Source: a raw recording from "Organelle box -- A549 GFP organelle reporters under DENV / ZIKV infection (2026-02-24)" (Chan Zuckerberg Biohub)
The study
Live human lung adenocarcinoma cells (A549), each well carrying one GFP-tagged organelle marker, are imaged in 3D every 6 hours on a spinning-disk confocal. There are two uninfected wells, one Dengue-virus well and one Zika-virus well for this marker. The collection allows organelles to be compared with and without infection.

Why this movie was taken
It is one field of uninfected control well B1, one of 18 uninfected fields with this marker, and was not chosen for what it shows. Left: GFP-tagged MAP4, a marker for microtubules, as a maximum projection that may not span the cells' whole depth; gamma 0.7, and the brightest parts can saturate. Right: label-free phase of the same field, one plane, reconstructed from brightfield. The scale is 0.352 µm per pixel. There are only 4 frames, at 0, 6, 12 and 18 h after the first; filming began a few hours after virus was added to the infected wells. Cells can move, divide or detach unseen between frames. Contrast is fixed, and bleaching, drift and focus are not corrected. Fields of one well may overlap and are not independent replicates.

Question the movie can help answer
Without virus, what do the MAP4 signal, cell shape and cell number do over 18 h, as a baseline for the infected wells?

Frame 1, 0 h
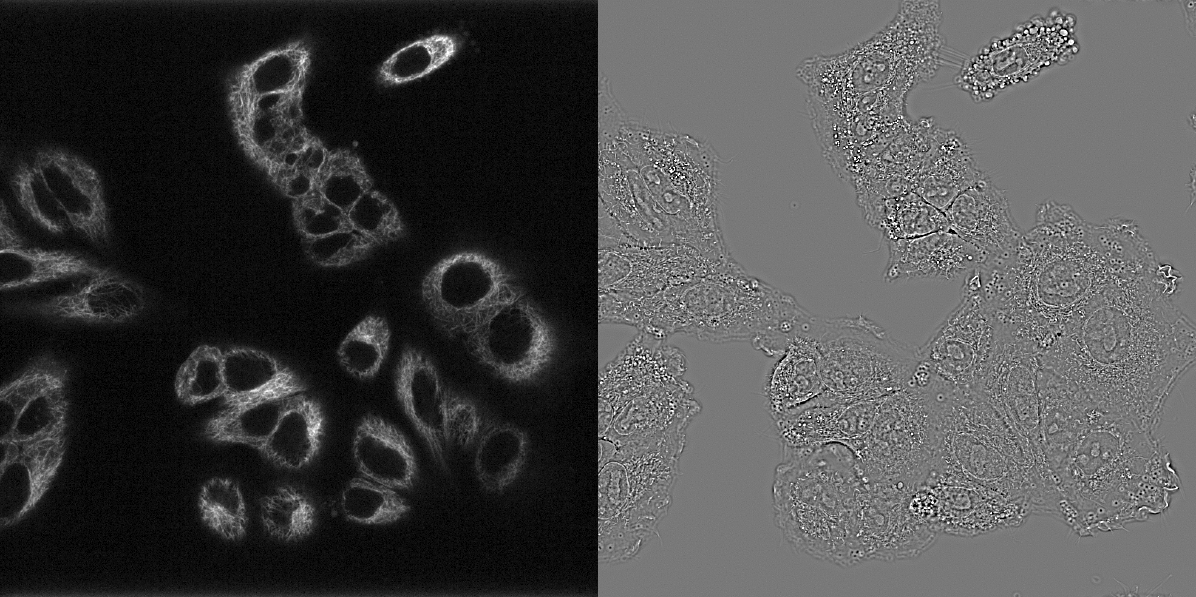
A549 cells are an epithelial-like lung cancer line that grows as adherent islands and keeps dividing while there is free space. MAP4 binds along the microtubule lattice and helps stabilise it, so its GFP tag reports microtubules. These tracks carry vesicles, position the ER and Golgi, and are rebuilt into a spindle at mitosis. In other work, Zika virus gathered microtubules into a cage around its replication sites, so this uninfected well shows what the network does without virus.

The cells are mostly in interphase: fine MAP4-decorated filaments wrap around dark nuclei that exclude the protein, and no spindle is evident. The network is denser on one side of many nuclei, probably near the organising centre. Phase shows cytoplasm spreading well beyond the MAP4 signal, so thin margins either hold few microtubules or lie outside the projected depth. Signal differs between neighbours, perhaps through expression level or cell height. The islands have open borders, some of them ruffled, leaving room to spread.

The upper chain of cells contains small MAP4-free pockets beside its nuclei, possibly vacuoles or nuclear fragments. Near it, a compact, bright cell with a beaded margin and thin fibres toward its neighbour looks retracted; it may be stressed, dying or preparing to divide.

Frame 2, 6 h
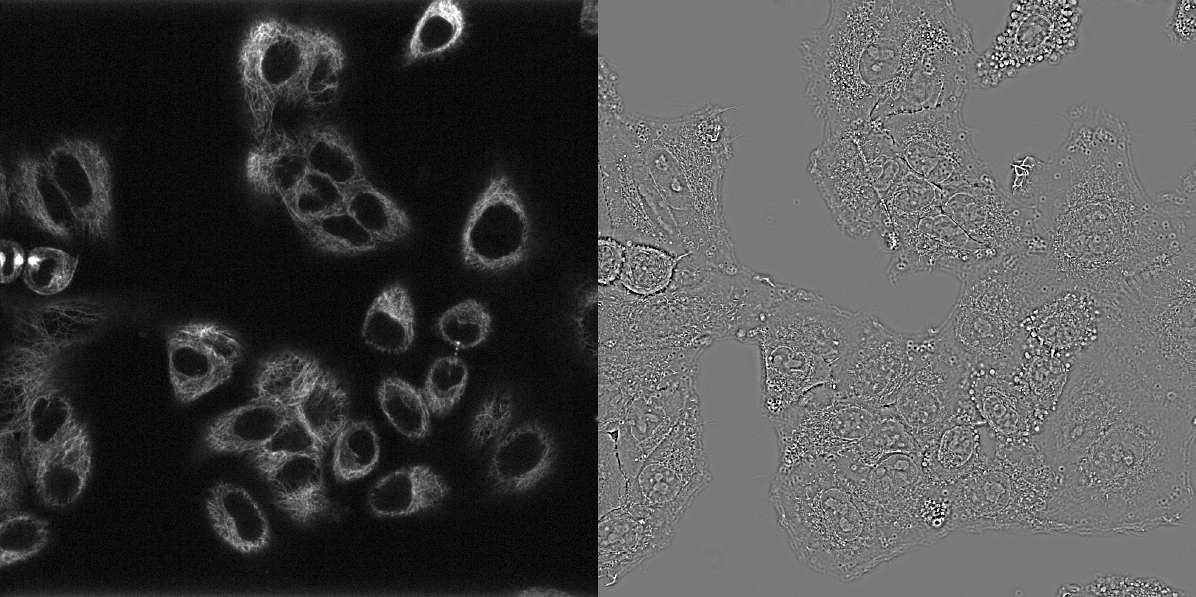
The uninfected population is dividing. At the left edge, two rounded daughters lie pressed together, each with an intense MAP4 wedge pointing at the thin unlabelled gap between them, as expected when the spindle midzone has been squeezed into two microtubule bundles late in division. Phase shows both still rounded while their neighbours remain flat. In the main island, another pair is further along: each daughter has rebuilt an interphase network around a small nucleus (about 10 µm across), yet a row of bright MAP4 spots still links them. This is probably the remaining intercellular bridge, whose packed microtubules persist until abscission. Their mother cannot be named across six hours. It need not be either of the large-nucleus cells seen nearby earlier: one is still present and a cell at the field's edge could be the other.

Elsewhere, cells keep filamentous networks while spreading and shifting within their islands, so that cell-covered area has grown from about 59% to 70% of the field. The upper chain's MAP4 network has separated into two groups although phase still shows cell contact. Its small pockets are less evident. The compact, beaded cell persists with one intact nucleus, so imminent death or division now looks less likely.

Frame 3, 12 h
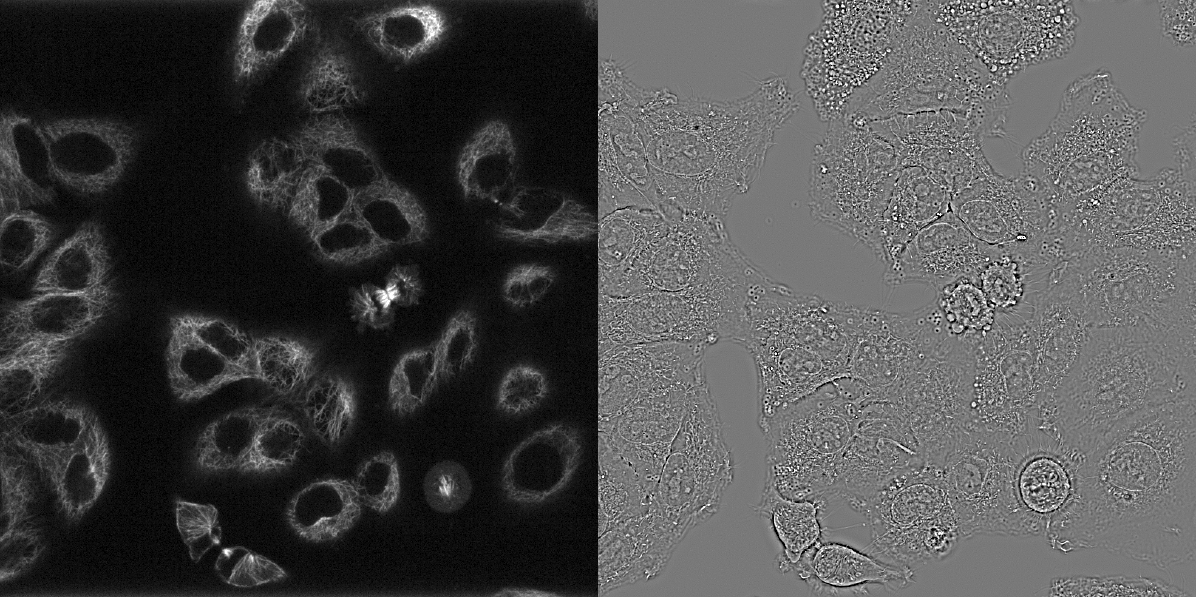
Division has become more widespread, and four cells or pairs now show successive stages of it. In the main island, one cell has rounded up and swapped its interphase network for a compact spindle. The faint, even MAP4 haze around it is probably unbound protein, since in other work mitotic phosphorylation weakens MAP4's grip on microtubules [PMC7479186]. Below the upper island, a later cell is splitting: asters fan into two blebbing daughters, dark gaps probably mark the separated chromosomes, and bright midzone bundles are pinched between them. At the island's lower edge, two angular daughters with radiating microtubules are later still: a bright, tapered MAP4 bundle in each faces the other across a small unlabelled gap, probably the midbody. They probably descend from the flat cell there earlier. The large-nucleus cell at the right has apparently become two, furthest along: both have interphase networks, a pair of bright MAP4 spots lies between them as in a remaining bridge, and each nucleus covers roughly 160 µm² where the single one covered about 280.

The left-edge daughters have probably flattened and rebuilt networks, and the earlier beaded bridge is gone, consistent with abscission.

The compact, beaded cell has spread against its neighbours and its MAP4 signal is less intense, arguing further against death, though it remains granular. A second, equally granular and MAP4-bright cell now lies at the top of the upper island; it could be a changed resident or a newcomer from outside the field.

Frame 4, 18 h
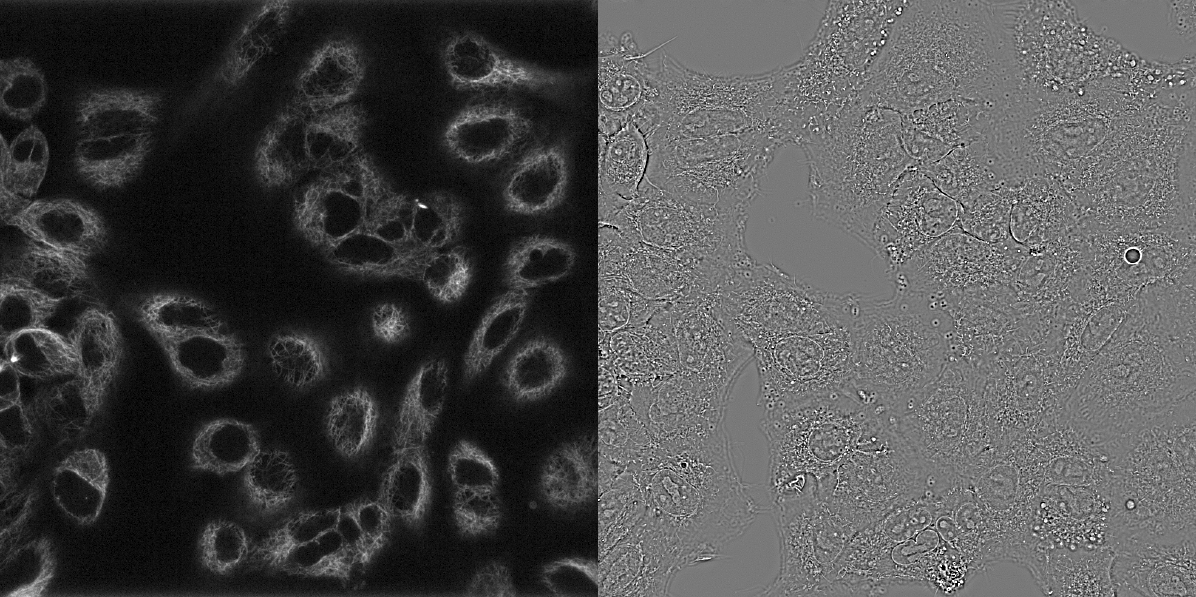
Most of the cells that were dividing have probably returned to interphase, and no spindle is evident now. Where the rounded cell held its spindle, two adjoining cells have rebuilt filamentous networks around separate nuclei, so they are probably its daughters. The blebbing pair is gone too; likely descendants lie among the cells below the upper island, but six hours of movement hides which. The angular pair's bridge has also disappeared, as have the spots between the two right-hand cells, consistent with abscission.

Division continues: compact MAP4 spots between cells at the left edge and in the upper island probably mark new or lingering intercellular bridges.

Growth and spreading have joined the upper islands, and cells now cover about 88% of the field, up from 79% six hours earlier, though a central gap remains. The crowded lower-edge group has several unequal MAP4-free compartments. Phase shows the main ones as smooth-outlined bodies, most with nucleolus-like spots inside, so they are probably crowded nuclei, one of them deeply indented, rather than vacuoles. The beaded cell has probably persisted: a granular cell near its last place is now dimmer and drawn out into a process.

The uninfected baseline is thus proliferation with transient microtubule rebuilding. Dense perinuclear MAP4 also occurs here, so it alone would not indicate a viral cage.

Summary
In A549 cells, interphase microtubules form a MAP4-decorated network around the nucleus that carries cargo and positions organelles. At mitosis the cell dismantles this network, builds a spindle, and then restores tracks in each daughter.

At 0 h the cells were mostly in interphase, in open-edged islands. By 6 h, a rounded left-edge pair had intense MAP4 between the daughters, while another pair with rebuilt networks remained linked by a beaded bridge. At 12 h, one rounded cell held a compact spindle, a blebbing pair was splitting, two angular daughters faced each other with bright bridge bundles, and a right-hand pair with rebuilt networks kept two bridge-like spots. By 18 h the spindle site held two interphase cells, probably its daughters, and new bright foci suggested other late divisions. Meanwhile the islands spread and merged around a remaining gap, and the compact, beaded cell spread by 12 h and probably survived to 18 h.

The system therefore combines growth with local, temporary microtubule rebuilding. Six-hour gaps hide most transitions, so these stages are a composite from different cells.

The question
Partly. Most cells kept filamentous MAP4 networks at 0, 6, 12 and 18 h, with marked cell-to-cell variation. Very bright, compact MAP4 accompanied division at 6 and 12 h and probably marked bridges at 18 h. MAP4 intensity fell mildly over 18 h: the median of MAP4-positive areas by about 12% and their bright end (90th percentile) by about 24%, while the area they covered grew. Spreading, bleaching or focus could each cause this. It is not a constant of uninfected cells, since across three other uninfected fields the bright end changed by between −23% and +11%. Near-saturated signal was rare. Cells rounded for division and otherwise stayed flat; cell-covered area rose steadily, from about 59% to 70%, 79% and 88% of the field. By eye, nuclei rose from about 30 at 0 h to about 39–40 at 6 and 12 h and nearly 50 at 18 h, with some uncertain at the edges. Divisions explain some of this, but migration contributes an unknown share. One field cannot give rates or well-to-well variation.

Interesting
1. At 12 h, two very granular, MAP4-bright cells in the upper island flank a smooth one. The granules could be lipid droplets, lysosomes or lamellar bodies, since A549 cells resemble alveolar type II cells. The contrast between neighbours is clear; its cause is unknown. BODIPY, LAMP1 and ABCA3 labelling would distinguish these.

2. Unequal MAP4-free compartments occur at 0 h in the upper chain and at 18 h in the lower-edge group. In phase the larger ones mostly have smooth outlines and nucleolus-like spots, so they are probably nuclei, one of them deeply indented at 18 h; crowding or faulty mitosis could explain their unequal sizes and shapes. The smallest pockets at 0 h remain unidentified and could be vacuoles or nuclear fragments. DNA and lamin staining, with lineage tracking, would test this.

3. Dividing pairs differ: the 6 h left-edge daughters are smooth and rounded, the 12 h pair beside the upper island blebs, and the angular pair at a free edge is already spreading while bridged. Stage, cortical tension or adhesion could explain this; confidence is low. Minute-scale imaging of myosin and MAP4, on patterned adhesive surfaces, would separate them.

